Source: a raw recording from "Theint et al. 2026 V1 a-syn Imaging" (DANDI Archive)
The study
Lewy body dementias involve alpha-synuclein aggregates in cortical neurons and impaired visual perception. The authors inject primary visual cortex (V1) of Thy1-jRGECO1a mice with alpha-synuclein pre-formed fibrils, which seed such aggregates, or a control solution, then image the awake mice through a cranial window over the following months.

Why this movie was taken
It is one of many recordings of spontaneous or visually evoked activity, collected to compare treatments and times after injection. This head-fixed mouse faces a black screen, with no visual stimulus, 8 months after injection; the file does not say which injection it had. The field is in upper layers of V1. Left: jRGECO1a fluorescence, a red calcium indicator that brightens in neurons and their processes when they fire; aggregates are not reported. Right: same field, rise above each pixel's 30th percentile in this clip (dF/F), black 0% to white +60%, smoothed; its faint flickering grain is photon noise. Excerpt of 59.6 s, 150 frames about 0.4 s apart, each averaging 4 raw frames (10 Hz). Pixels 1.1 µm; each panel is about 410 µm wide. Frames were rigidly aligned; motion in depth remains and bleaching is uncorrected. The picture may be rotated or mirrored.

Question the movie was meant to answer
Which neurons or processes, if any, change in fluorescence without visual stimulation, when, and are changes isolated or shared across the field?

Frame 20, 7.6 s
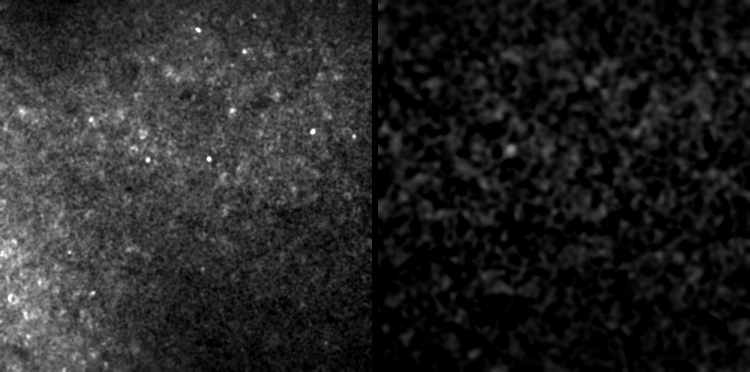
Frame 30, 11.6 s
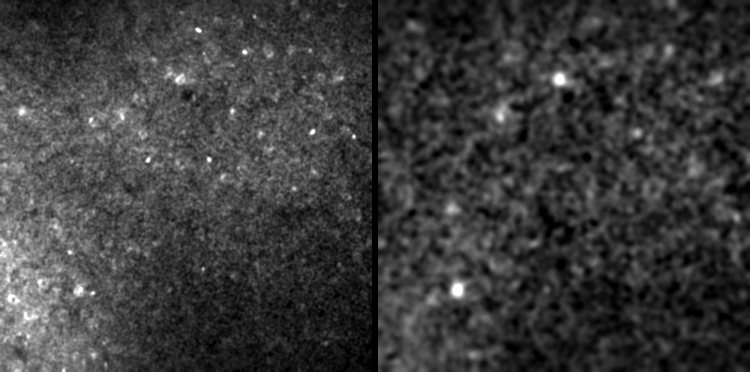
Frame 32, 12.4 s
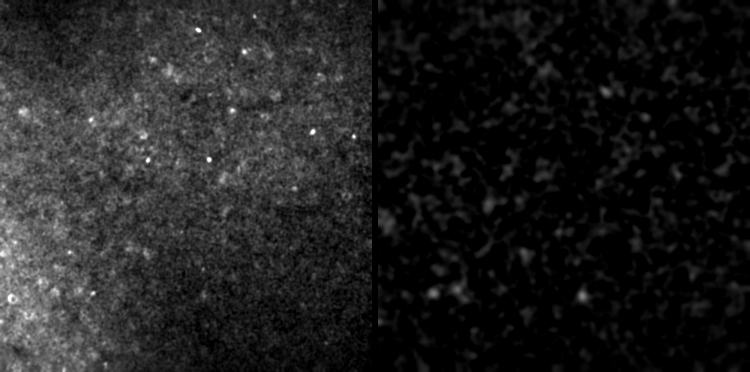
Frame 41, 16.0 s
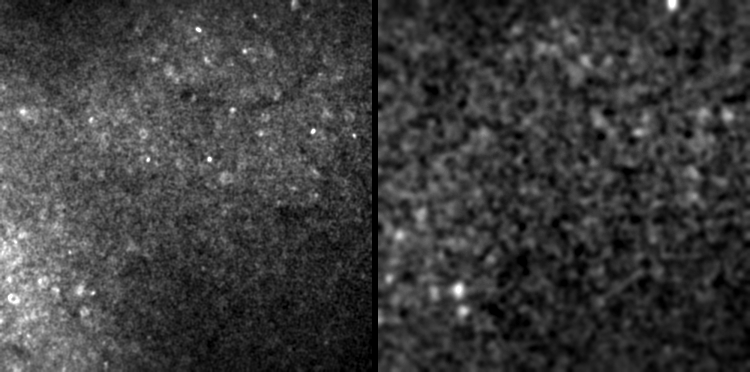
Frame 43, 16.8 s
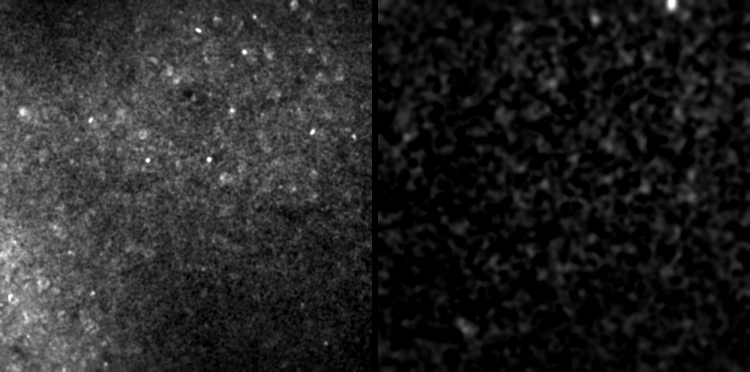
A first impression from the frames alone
The same two outer cluster neurons light together at 6.8, 16.0, 55.2 and 56.0 s: a recurring assembly, or a repeating plane of focus. Note 14 treated the two outer-cluster cells of 55.2 s as new after the movement. The close-ups show paired spots at matching positions at 6.8 s (weak) and 16.0 s. The 16.0 and 56.0 s sets also share a third cluster soma, and the second inner-edge neuron of 16.0 s appears to light again at 55.2 and 57.6 s. The usually recurrent cluster-edge neuron is bright at 16.0 s but absent at 56.0 s. Two readings compete. The first is a small neuronal assembly recruited repeatedly, which would be notable in spontaneous V1 activity. The second is tissue that shifts to the same alternative depth each time, since 16.0 s and 54.8–56.0 s are the moments with signs of depth movement. The weak pair at 6.8 s, with neuropil nearly settled and no noted shift, favours firing. Positions were matched by eye on contact sheets.

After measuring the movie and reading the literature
Two mouse vision neurons light up together repeatedly
Two brain cells about 50 µm apart brightened at nearly the same time in three episodes within a minute; the first two look like real firing, the third came while the tissue had moved, and the match is only slightly better than chance would give.

Some tests could not be run: there is no calcium-insensitive channel, depth stack, behaviour trace or full-length recording here. The cause of the brightening is therefore inferred.

Two cell bodies at the outer edge of the lower-left cluster brighten together in 3 of 3 claimed episodes, at positions repeating within about 2 pixels. Cell A rises 28% at 6.8 s, 36% at 16.0 s and about 64% at 55.2 and 56.0 s; cell B rises 29-39%, 30% and 42-46%. The reader's matching by eye was good, with reservations. B leads A by about 0.4-0.8 s near 6.8 s, B is weak at 16.0 s, and the 'third' cluster cell is barely raised then. The recurring inner-edge cell and the missing edge cell are confirmed.

The third episode differs from the first two. At 54.8 s the imaging plane truly changes. Spots elsewhere that appear only with that change serve as depth markers. At 6.8 s none of 22 is clearly lit and at 16.0 s one is, against 17-20 of 22 during the change. A repeated visit to the same depth is thus rejected for 6.8 s and unlikely for 16.0 s, where four of 22 markers are slightly raised and the image is mildly altered. Spontaneous firing is the best reading of these two episodes.

Do the two cells fire as a unit? The evidence is mixed. From the early episodes alone, 15% of shuffled data sets hold a pair as well correlated, and among all detected spots 54 pairs are better. Without those two episodes nothing remains (rank 176 of 703). But in the late period this pair has the highest correlation of 703, even with the depth index removed, and it ranks third early. Scoring both periods together and allowing for every pair gives p of about 0.03, with one pair scoring higher. That is a hint of shared timing, not a demonstrated assembly; a common drive such as movement would do the same. My first estimate of pure chance was too strong.

Three of four other recordings show more repeated pair overlap than chance after shared brightness is removed; the fourth does not. This pair cannot be followed there. The 0.4 s averaging hides finer order but cannot create spots at two fixed sites.

Recurrent spontaneous ensembles in mouse visual cortex are published with far longer recordings, and false correlation from depth motion is known. Nothing new in kind remains. The source preprint could not be opened, and the injection given is unknown, so nothing here bears on synuclein.

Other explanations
(a) Chance overlap, found because many pairs exist. About 30%. For: early data alone, 15% of shuffles contain a pair as correlated (16%); among 82 spots it ranks 55 of 3321 and 99% of shuffles match it; 64% of shuffles hold at least one pair sharing two events; with both early episodes dropped r falls to 0.09, rank 176 of 703. Against: the pair stands out late as well as early.
(b) The same alternative plane each time. About 10% for all three; rejected at 6.8 s and unlikely at 16.0 s by the depth markers. For: correlation z -3.7, residual shift 0.4 px and puncta 0.94 at 41. For 138-146 the plane change is certain; how much of A and B's brightening it causes is undecided: they follow the other spots (r 0.89, 0.91 over 139-150), yet rise again at 141 and 146 while the depth index falls, and covary beyond it.
(c) A specific assembly wired as a unit. About 10%. For: rank 1 late, rank 3 early, E joins at 41 and 138-146. Against: weak third cell, B leading A at 6.8 s, only two undisturbed episodes.
(d) Neuropil or global brightening: unlikely; A-B r stays 0.32-0.33 after removal.
(e) Processing. The left panel used for traces is a 4-frame average (0.4 s), aligned, resized and smoothed by 1 px. Averaging cannot create spots at two fixed sites but hides order below 0.4 s and could merge successive transients. The percentile baseline affects only the right panel. One 60 s excerpt of 300 s limits the number of events. No identical consecutive frames.

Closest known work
Nearest: PMC8376248 (opened in passages): ensembles in layer 2/3 of awake mouse visual cortex recur in spontaneous activity and are tested against shuffled activity. Same: recurrent spontaneous coactivity in V1. Differs: multiplane, GCaMP, many cells, long recordings. Left as new: nothing in kind; only this one pair in a different mouse line, unproven.
PMC7318612 (opened in passages): z-motion of several microns in awake mice changes ROI brightness and distorts correlations, though somata about 10 µm wide change relatively little. Same: the depth confound. Differs: boutons, reference volume.
PMC8643497 (opened in passages): striatal fibril seeding raised whisking-associated pairwise correlations in S1, compared with circularly shifted traces; stationary epochs did not differ. Same: fibril model, pairwise correlation. Differs: S1, group comparison; the injection of this mouse is unknown.

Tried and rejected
Circular-shift p for the pair alone (p<0.01; 0.0145 in a check with another trace measure) ignores selection. Early-only all-pair nulls ignore that the pair was first noted late; the joint test replaced them and changed my first verdict of 'chance only'. Mean early correlation of the top late-correlated pairs is not consistently above chance (top 20 raw p 0.27; depth-removed p 0.04), so there is no clear general rule that late partners are early partners. Whole-image correlation flagged 41 mildly, but activity can lower it, so quiet markers were used. The local depth index with cells masked gave -1.9 at 17, -0.3 at 18, +1.8 at 41, +7 to +9.8 at 138-142. The left-panel peak finder caught a neighbouring spot at (14,241) instead of A in some frames; fixed masks were used.

